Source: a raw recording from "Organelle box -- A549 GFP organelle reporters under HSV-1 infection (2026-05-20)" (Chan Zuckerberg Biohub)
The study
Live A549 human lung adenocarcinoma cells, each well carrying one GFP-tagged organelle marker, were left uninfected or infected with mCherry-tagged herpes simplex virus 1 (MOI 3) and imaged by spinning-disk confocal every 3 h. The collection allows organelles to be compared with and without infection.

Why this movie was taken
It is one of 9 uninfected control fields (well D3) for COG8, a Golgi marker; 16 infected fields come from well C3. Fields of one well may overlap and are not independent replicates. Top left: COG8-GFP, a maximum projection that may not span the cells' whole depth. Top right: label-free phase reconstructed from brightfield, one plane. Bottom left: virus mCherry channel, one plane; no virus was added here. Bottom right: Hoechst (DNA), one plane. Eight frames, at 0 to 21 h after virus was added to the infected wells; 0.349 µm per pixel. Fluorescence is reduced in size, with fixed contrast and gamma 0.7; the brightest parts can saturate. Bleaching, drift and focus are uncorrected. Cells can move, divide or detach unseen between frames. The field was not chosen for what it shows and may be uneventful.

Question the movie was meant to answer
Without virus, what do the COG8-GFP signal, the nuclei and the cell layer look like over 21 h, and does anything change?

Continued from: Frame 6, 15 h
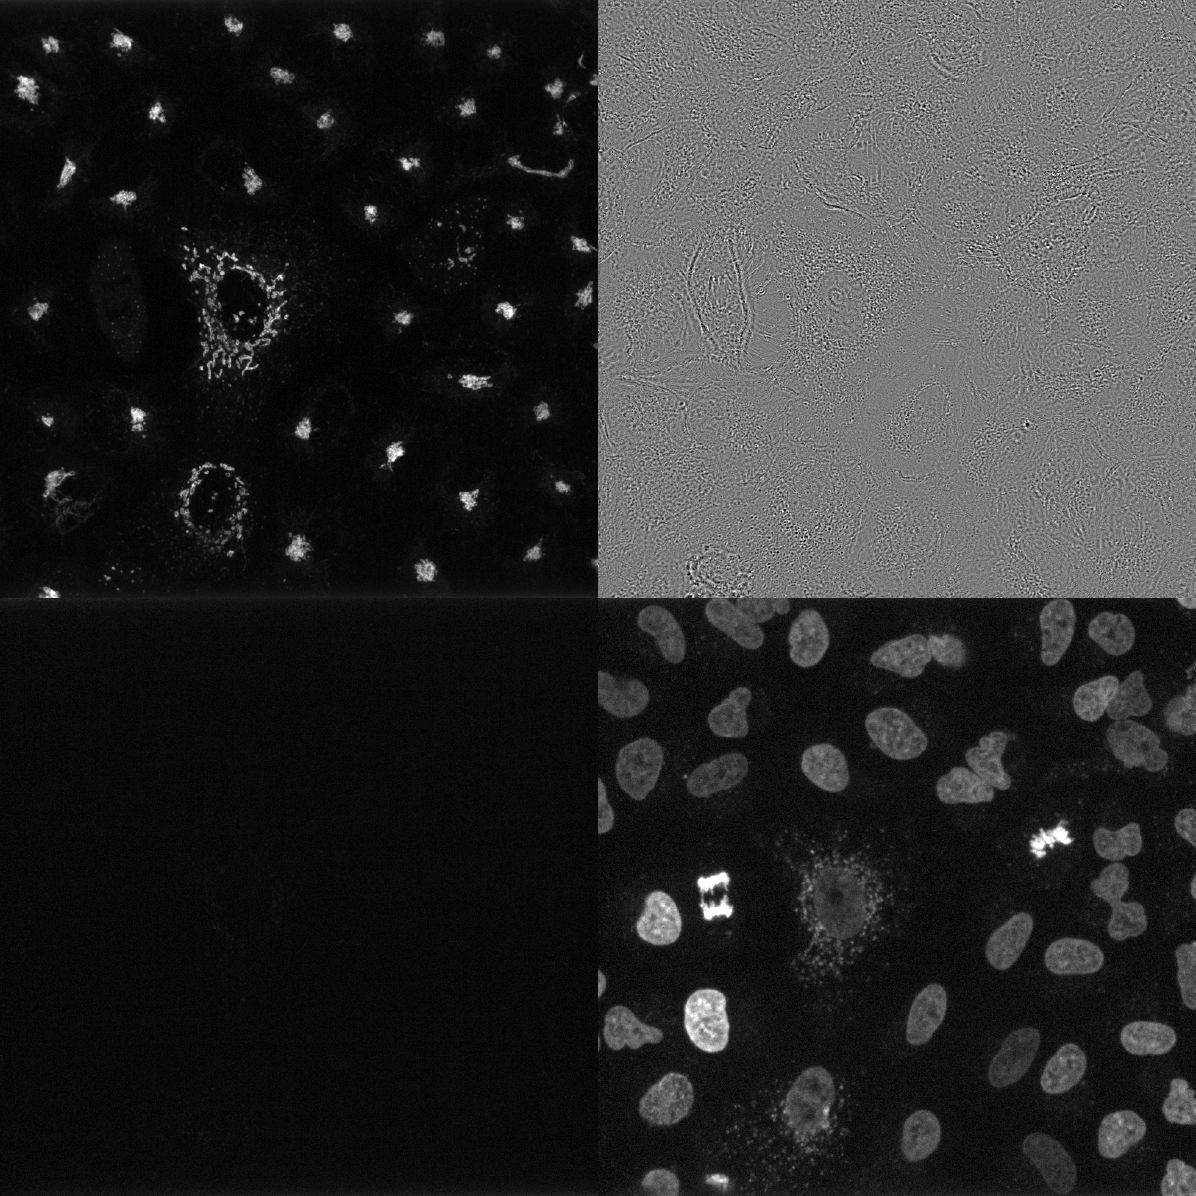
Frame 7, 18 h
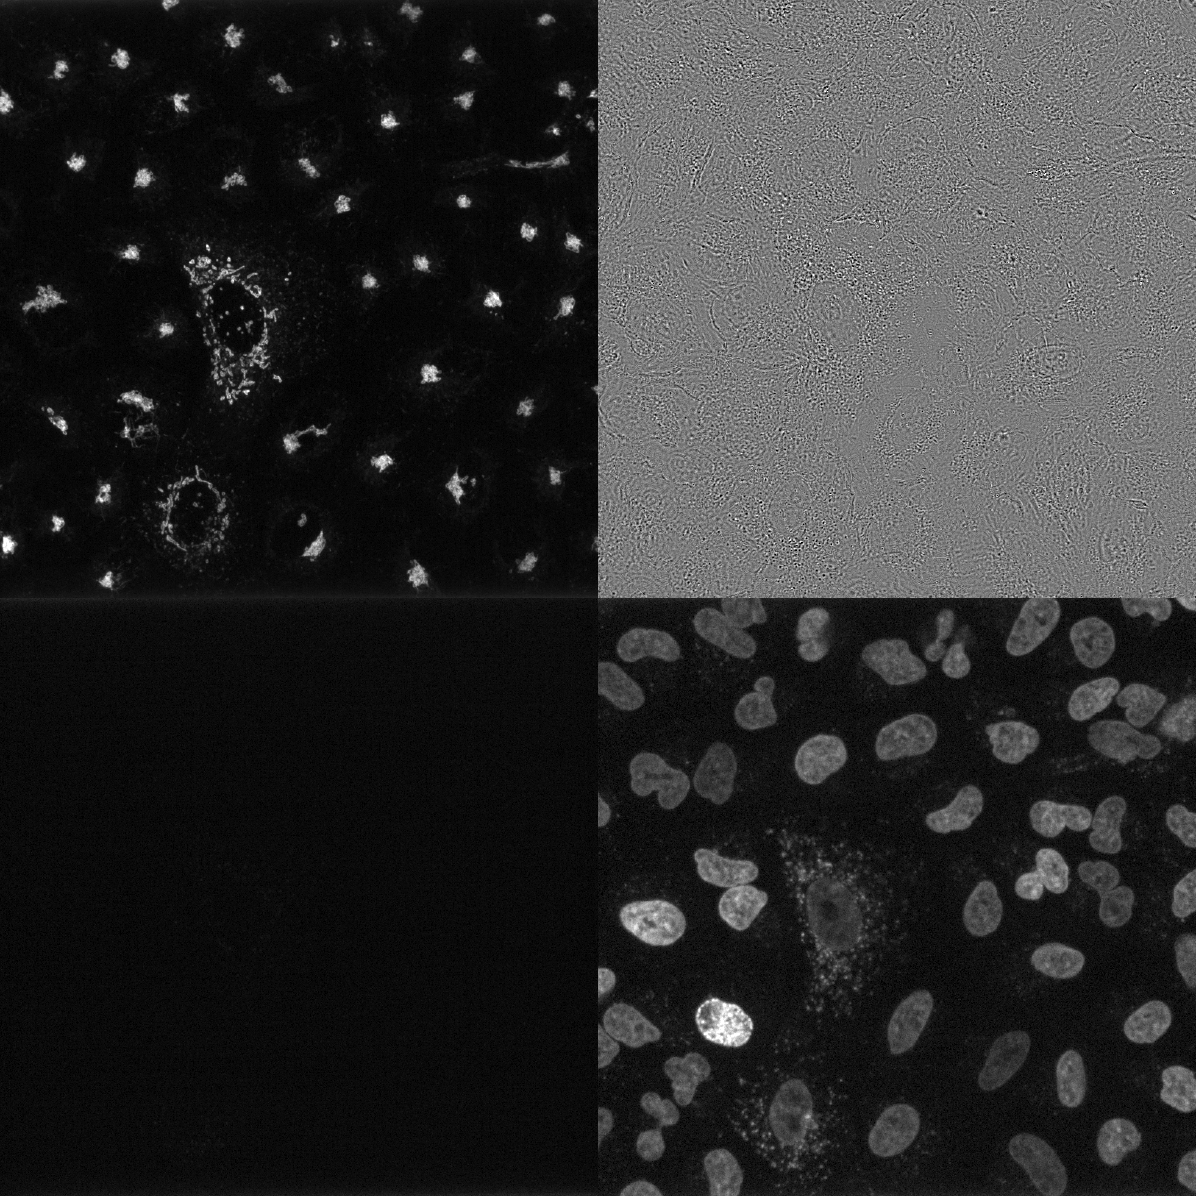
Mitotic exit dominates this interval. The anaphase cell left of center has become two interphase daughters, each with a compact COG8 cluster on the side facing away from its sister, so Golgi haze again became clusters within 3 h. No strand joins their nuclei now, favoring trailing arms or bridges since resolved. The ragged mitotic cell at right has probably yielded two lobed nuclei. It had not yet reached anaphase at 15 h and divided unseen, so chromatin bridges and uneven envelope reassembly both remain possible causes of the lobing.

Near the top edge, two small nuclei, one pinched into a dumbbell, now lie where a single nucleus with one compact cluster probably lay at 15 h. Each has a small, faint COG8 patch on its outer side, so these are probably newborn daughters caught while gathering their Golgi.

The lower-left cell with a partial COG8 network has probably divided too: two multilobed nuclei with clustered COG8 now lie nearby, as that network predicted, though the adjacent mitotic cell complicates lineage.

Above them, a bright interphase nucleus has become coarsely granular, probably prophase, while its compact COG8 cluster has opened into a dense bar and a separate lacy group over the nucleus. With the 3 h cell, this again pairs chromatin condensation with Golgi unlinking.

The two altered cells remain undivided, with COG8 still dispersed, and the virus channel stays empty.

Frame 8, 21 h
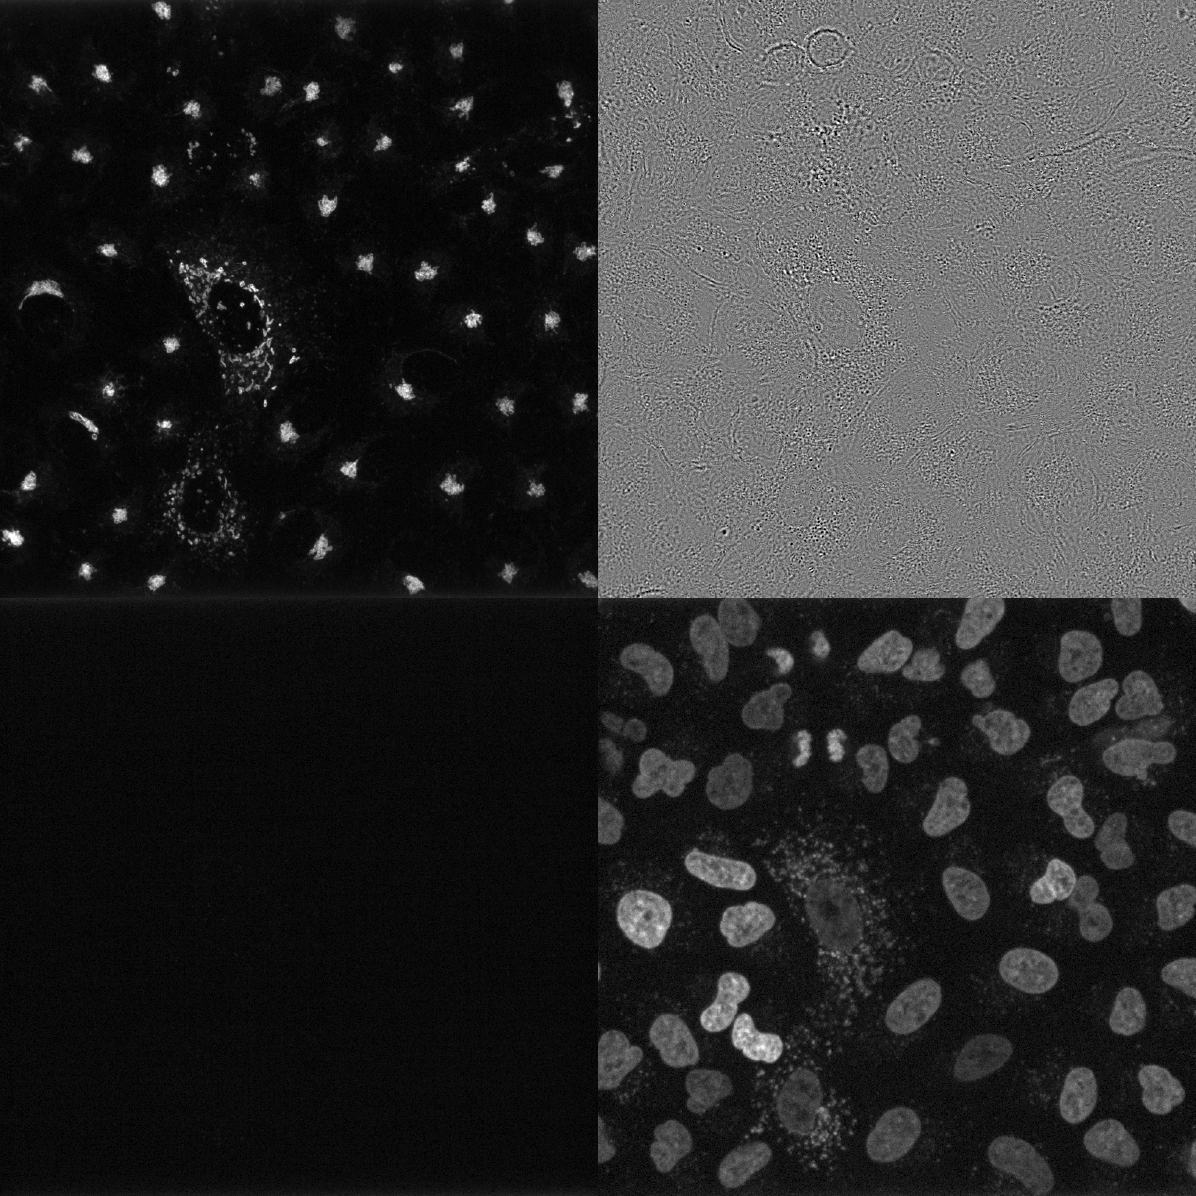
The 18 h prophase prediction is borne out: that brightly stained cell has almost certainly divided, leaving two nuclei still brighter than their neighbors, each near a compact COG8 cluster. The Golgi has thus gone from unlinked elements to two rebuilt clusters within 3 h. Both daughters are bilobed although the mother nucleus was a smooth oval, so lobing can arise during mitotic exit, possibly as envelope re-forms around unevenly gathered chromosomes.

Above the central altered cell, an interphase cell has reached anaphase, its two chromatin plates ringed by COG8 puncta. Here Golgi fragments are clear, whereas the 15 h anaphase cell had mostly haze; its plates were slightly closer together, so cells may differ or puncta may re-form as anaphase proceeds. Near the top edge, a probable telophase pair has rounded daughters and faint COG8 puncta.

Near the right edge, the cell with satellite nuclear bodies has drawn its stretched Golgi back into a cluster about 8 µm long, apparently without dividing, so interphase cells can also remodel the ribbon reversibly.

The two altered cells never visibly divided; the lower one's COG8 ring has broken into finer puncta. Uninfected cells thus disperse their Golgi reversibly in mitosis and persistently in these two cells, against a virus channel that stayed empty for 21 h.

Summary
These uninfected A549 cells kept proliferating as their sheet closed. COG8, part of the COG vesicle tether, marks the Golgi, which stayed a compact juxtanuclear cluster in most interphase cells. In other mammalian cells, microtubules and dynein maintain this arrangement, and mitotic kinases undo it so that both daughters inherit Golgi material.

That cycle recurs here. A 3 h cell with granular chromatin had an open COG8 ring. Mitotic cells at 6, 9, 12, 15 and 21 h, and probably an edge cell at 0 h, had puncta or diffuse haze. At 9 h probable newborn daughters had loose patches, which were single clusters by 12 h; daughters of the 15 h anaphase cell had compact Golgi by 18 h. The 18 h prophase-like cell had become two bright daughters with compact clusters by 21 h.

Spreading and migration cut bare area from about 11% of the field to 3% at 3 h and 1% at 6 h, with none measurable from 9 h. Nuclei roughly doubled, from about 30 to nearly 60, through division and probably some entry into the field. Two atypical cells kept dispersed Golgi throughout and never visibly divided. A third, near the right edge, stretched its Golgi to about 23 µm at 15 h and recompacted it by 21 h, apparently without dividing.

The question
The movie answers this clearly for this field, but only partly for uninfected cells generally. COG8 stays mostly compact and juxtanuclear, with reversible mitotic dispersal (6, 9, 12, 15 and 21 h), opening before division (3 and 18 h), occasional interphase stretching (right edge, 0 to 18 h) and persistent dispersal in two cells (all frames). Nuclei become more numerous and more often lobed (roughly 15% of outlined nuclei at 0 h, half at 21 h), while the layer changes from gapped to continuous (0 to 9 h). The virus channel stays at background.

Sampling every 3 h hides the mitotic steps and makes several lineages uncertain. One field from one well cannot establish normal frequencies, and bleaching and focus prevent firm claims about total COG8. It shows no infection effect; it warns that scattered Golgi in a single cell does not by itself indicate HSV-1. In one infected field viewed for comparison, by contrast, COG8 was scattered across most cells by 12 h, as mCherry rose.

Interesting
1. Two cells combine persistently scattered COG8, dim nuclei and cytoplasmic Hoechst puncta. The association rests on two cells and is not exclusive: in two other uninfected fields of this well, Hoechst puncta also surround bright nuclei, some with stretched Golgi. Senescence, stress or altered dye handling are possible. Staining for senescence-associated β-galactosidase, LysoTracker and mitochondrial DNA, with an EdU pulse and a DNA-content measurement, would separate these.

2. COG8 opens before several probable divisions: into a ring (3 and 9 h), or a cluster trailing a fine network or separate elements (12, 15 and 18 h). This may be G2 or prophase ribbon unlinking, which other work finds is needed for mitotic entry (PMC9263219), and could help predict mitosis. I am moderately confident, and most so for the 18 h cell, because its bright nucleus aids tracking. The right-edge cell warns that an extended Golgi alone is not predictive. Imaging every 5 min with a FUCCI or PCNA reporter, with and without CDK1 or PLK1 inhibition, would test timing and cause.

3. Some daughter nuclei are lobed although their mother's was smooth (15 to 21 h). Uneven envelope reassembly, missegregation, or Hoechst or light damage could contribute; in other cells, peroxide deformed nuclei most often when given during mitosis (PMC6548778). The change is fairly clear, its cause uncertain. Lamin and H2B imaging with reduced light and no Hoechst, plus γH2AX staining, would discriminate.

